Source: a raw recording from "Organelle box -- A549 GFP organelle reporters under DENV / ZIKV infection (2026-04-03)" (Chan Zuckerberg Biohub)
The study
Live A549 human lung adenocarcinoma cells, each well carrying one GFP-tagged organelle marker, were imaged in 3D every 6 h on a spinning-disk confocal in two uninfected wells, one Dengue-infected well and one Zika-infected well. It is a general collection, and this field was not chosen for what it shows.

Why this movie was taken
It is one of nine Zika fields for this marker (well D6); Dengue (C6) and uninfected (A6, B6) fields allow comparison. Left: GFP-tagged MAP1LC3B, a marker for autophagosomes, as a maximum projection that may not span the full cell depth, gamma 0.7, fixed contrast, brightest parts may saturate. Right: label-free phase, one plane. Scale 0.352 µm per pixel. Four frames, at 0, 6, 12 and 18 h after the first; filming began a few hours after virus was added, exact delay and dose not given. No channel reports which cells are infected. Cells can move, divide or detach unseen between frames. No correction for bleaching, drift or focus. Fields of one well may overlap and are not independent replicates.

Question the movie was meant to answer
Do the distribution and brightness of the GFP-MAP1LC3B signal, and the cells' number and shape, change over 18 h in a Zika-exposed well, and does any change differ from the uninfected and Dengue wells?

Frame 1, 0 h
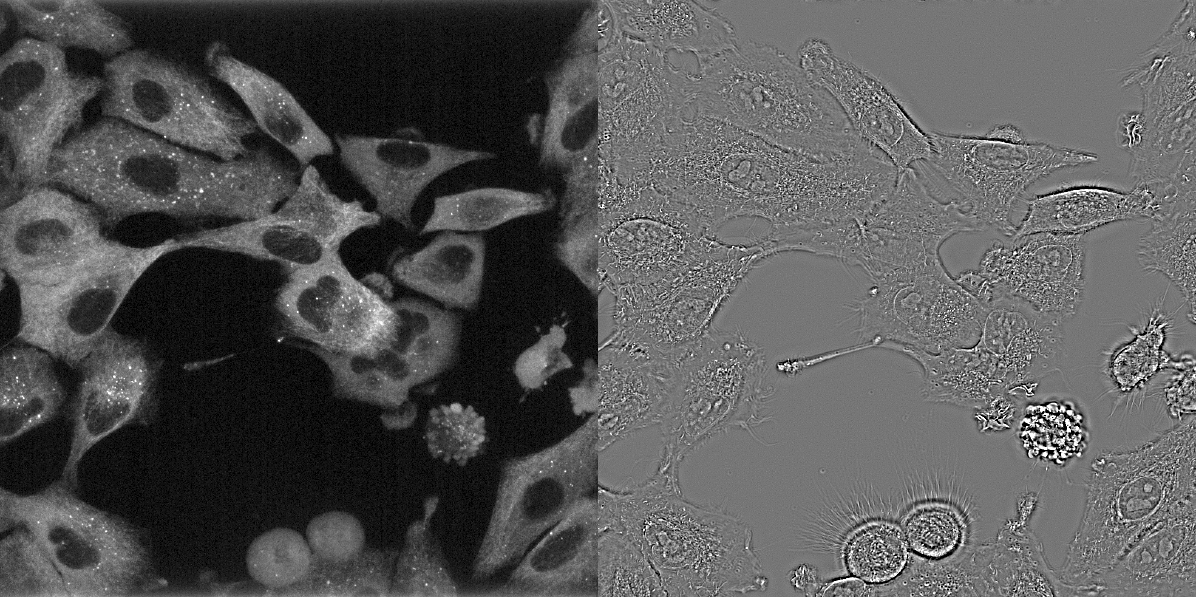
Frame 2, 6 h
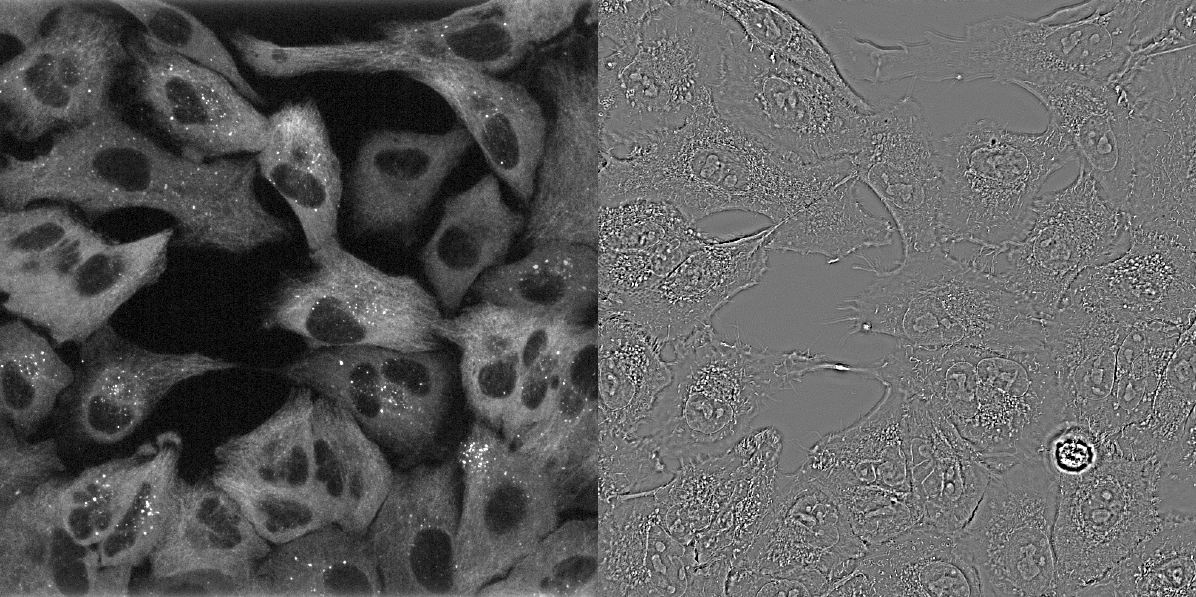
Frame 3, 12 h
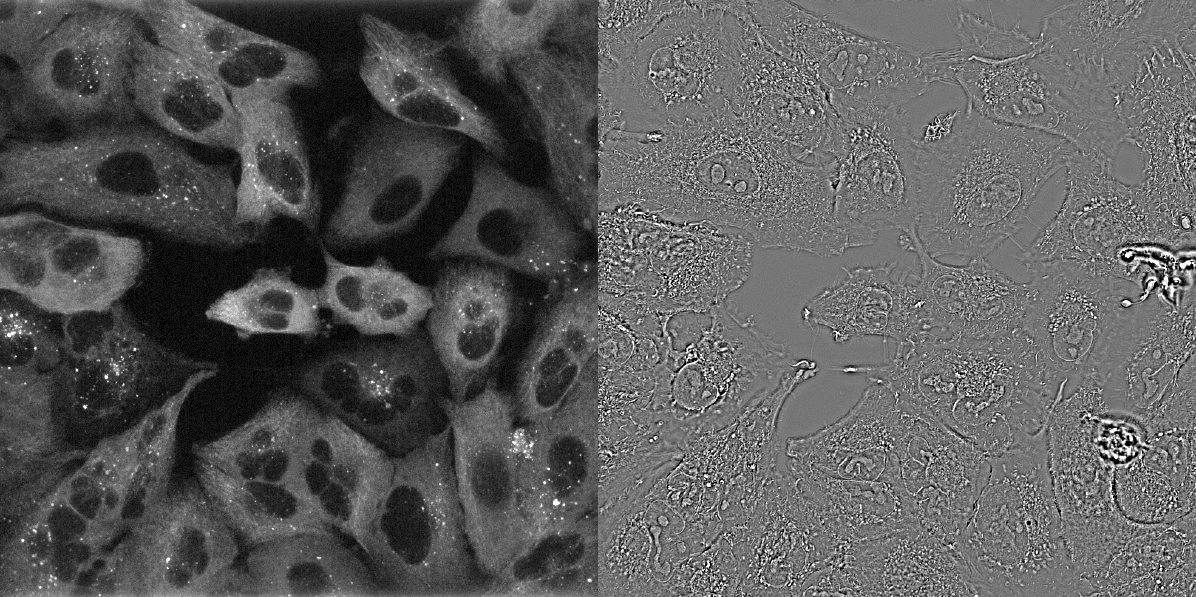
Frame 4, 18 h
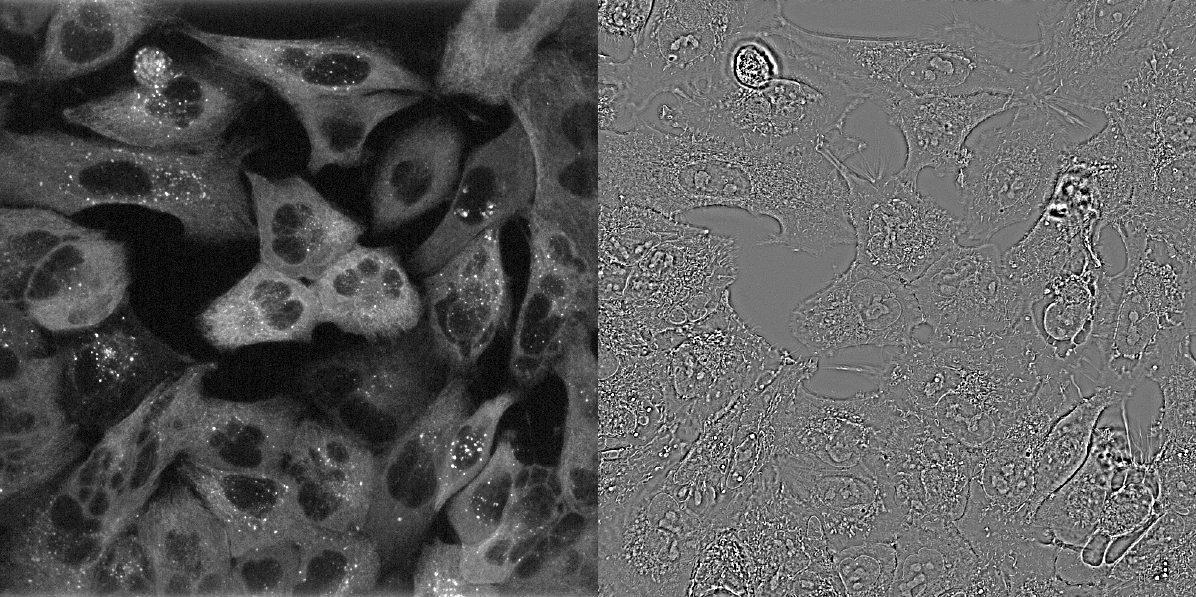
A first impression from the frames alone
Both probable divisions are followed by lobed nuclei in both sisters, so nuclear lobing may arise at mitotic exit. Frames: the bright gap cell has one smooth oval LC3B-poor nucleus at 6 h. At 12 h two small cells of similar total LC3B lie there, each with a grooved or divided nucleus, and the lobes persist at 18 h. The round pair at 0 h is followed by two flat cells whose several nuclear lobes face each other across a straight shared border. Inference: in both probable lineages the parent looks normal or mitotic and both sisters are lobed, which favours an origin in spindle, chromosome or nuclear-envelope reassembly faults over gradual folding in interphase. At least one nucleus reassembled as a single folded body, so missegregation need not explain every case. Lineage is inferred across 6 h gaps. Lobed nuclei also occur in uninfected wells, so the reporter line, culture or imaging could be enough.

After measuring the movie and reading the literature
Lobed nuclei sometimes, not always, follow cell division
In at most three of seven apparent divisions of these lung cancer cells, one of them in a well without virus, both new cells had lobed or divided nuclei; the others kept single nuclei, and one nucleus gained lobes with no division seen.

What cannot be tested comes first. There is no DNA, lamin or infection marker and there are six hours between frames, so ancestry, missegregation and nuclear reassembly are not observed. The one test available, the shape of nuclei after apparent divisions, speaks against a general rule.

Nuclei show as areas poor in LC3. The first reader saw two divisions in a Zika-exposed field, each giving two lobed sisters. One stands as likely: a bright cell with one roughly oval nucleus at 6 h (solidity about 0.90) is followed at 12 h by two small touching cells with divided nuclei (0.77-0.87 and 0.54-0.59) and summed LC3 within 7%. Its history before 6 h is unclear.

The other was probably misread. The two round cells at 0 h are each close to the size of single mitotic cells elsewhere and lack a nuclear outline, so they look like two mothers. Phase borders show three cells in the later cluster, and the third has a single notched, nearly oval nucleus.

In all, both progeny were lobed in at most 3 of 7 scorable events across four fields, one of the three in an uninfected well. Four of seven gave single-bodied nuclei. Of four where a mitotic or round parent was seen, one gave two lobed cells: in ZIKV_4, a smooth nucleus (0.93) was followed by a mitotic cell with a ring-like figure and two lobed neighbours. A Dengue anaphase gave two smooth nuclei. In ZIKV_6 a nucleus went from one notched body to two or three between 6 and 18 h with no division seen, the gradual change the first reader disfavoured. Selection was by hand and unblinded.

Projection could join or split lobes, but single-plane phase shows matching rims, so it did not create them. Whole-field counting failed its visual check and supports no comparison between wells. Multi-bodied nuclei were present from the first frame in Zika, Dengue and uninfected2 fields.

The best reading is that division is one source of lobed nuclei in this line and interphase change another; which dominates is open. The nearest paper opened shows raised mitotic errors and micronuclei in Zika-infected neural progenitors; progerin cells become strongly lobed only after division. Zika NS4A inhibiting ANKLE2 is a lead for a virus effect, untested here. The remainder is a modest new example of a known kind.

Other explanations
1. Interphase folding or fragmentation is the main source: 35%. For: ZIKV_6 bottom cell; rearranging lobes in the main field's dim central cell. Against: ZIKV_4, smooth to lobed around a caught mitosis. An unseen division between frames is not excluded in either cell.
2. Wrong lineage: gap pair are not sisters of that parent, 20%; round cells at 0 h are not one sister pair, 70%. The size and border evidence supports the second.
3. Zika-specific fault: 6%. For: the most extreme many-bodied cells at 18 h, about 10 and 13 bodies by eye, are in ZIKV_4 and ZIKV_6. Against: multi-bodied cells already at 0 h in Zika, Dengue and uninfected2_1; probable lobed progeny without virus; one well per virus; no infection readout.
4. Reporter, culture or imaging stress as the cause of the baseline: cannot be separated from A549 aneuploidy, no parental line.
5. Projection: under 5% for the existence of lobes, because single-plane phase shows matching rims in the cluster. It could still make overlapping lobes look joined, or clefts look like separate bodies, so body counts are uncertain.
Percentages are for separate questions and do not sum to 100.

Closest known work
PMC5180086 (opened), nearest: Zika in human neural progenitors; live H2B imaging from 24 h after infection shows laggards, multipolar spindles, micronuclei and aberrant mitosis more often than mock. Same: abnormal nuclei from division in Zika cultures. Differs: cell type, DNA marker, 10 min interval, at least 500 mitoses per condition.
PMC13327547 (opened): in U2OS with progerin, pronounced lobing appears only after division and reassembly. Same smooth-parent to lobed-daughter logic; different cause and cell; no virus.
PMC11103583 (opened): review; ANKLE2 governs nuclear reassembly, its loss gives abnormal nuclei, and Zika NS4A binds and inhibits it (fly brain). Mechanistic lead only.
PMC11796389 (opened): ANKLE2 promotes Zika replication; passages read do not report lobed daughter nuclei.
Abstracts only: PMC11379398 and PMC11835388 (Ankle2 reassembly defects in Drosophila), PMC13761373 (blebs typically within 12 h of mitotic exit), PMC11647624 (vimentin-driven nuclear dysmorphia).
Left as new: only a few examples of the known pattern in an A549 LC3 reporter line, with no established virus effect.

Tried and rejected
Whole-field segmentation: small-body area fraction at 18 h was 0.146-0.171 in Zika fields, 0.091 in Dengue, 0.096-0.134 in uninfected, but overlays show contours on gaps and missed nuclei, so no well comparison is made.
Seeded nuclei, first pass: outlines leaked into cell edges and even smooth nuclei read 0.85-0.92, so only the gap parent is quoted from it. Second pass: cleaner, but it lost four nuclei (gap parent, ZIKV_4 left at 18 h, two in uninfected1_4), clipped a few at the box edge and is threshold-sensitive; those lost are scored by eye.
Measurements against my reading: the gap-left cell reads 0.87 at one threshold at both 12 and 18 h; the lower cluster cell falls to 0.82-0.85 at 12 h, partly from an attached dim patch and a clipped neighbour, so 'nearly oval' is a judgement; the notched ZIKV_6 nuclei (0.80-0.86) overlap some called lobed.
First diameter method merged cells (28.0 and 23.4 µm) and was replaced by half-maximum radius, where half the rays on the pair were blocked.
Uninfected2_1 mitoses could not be followed.

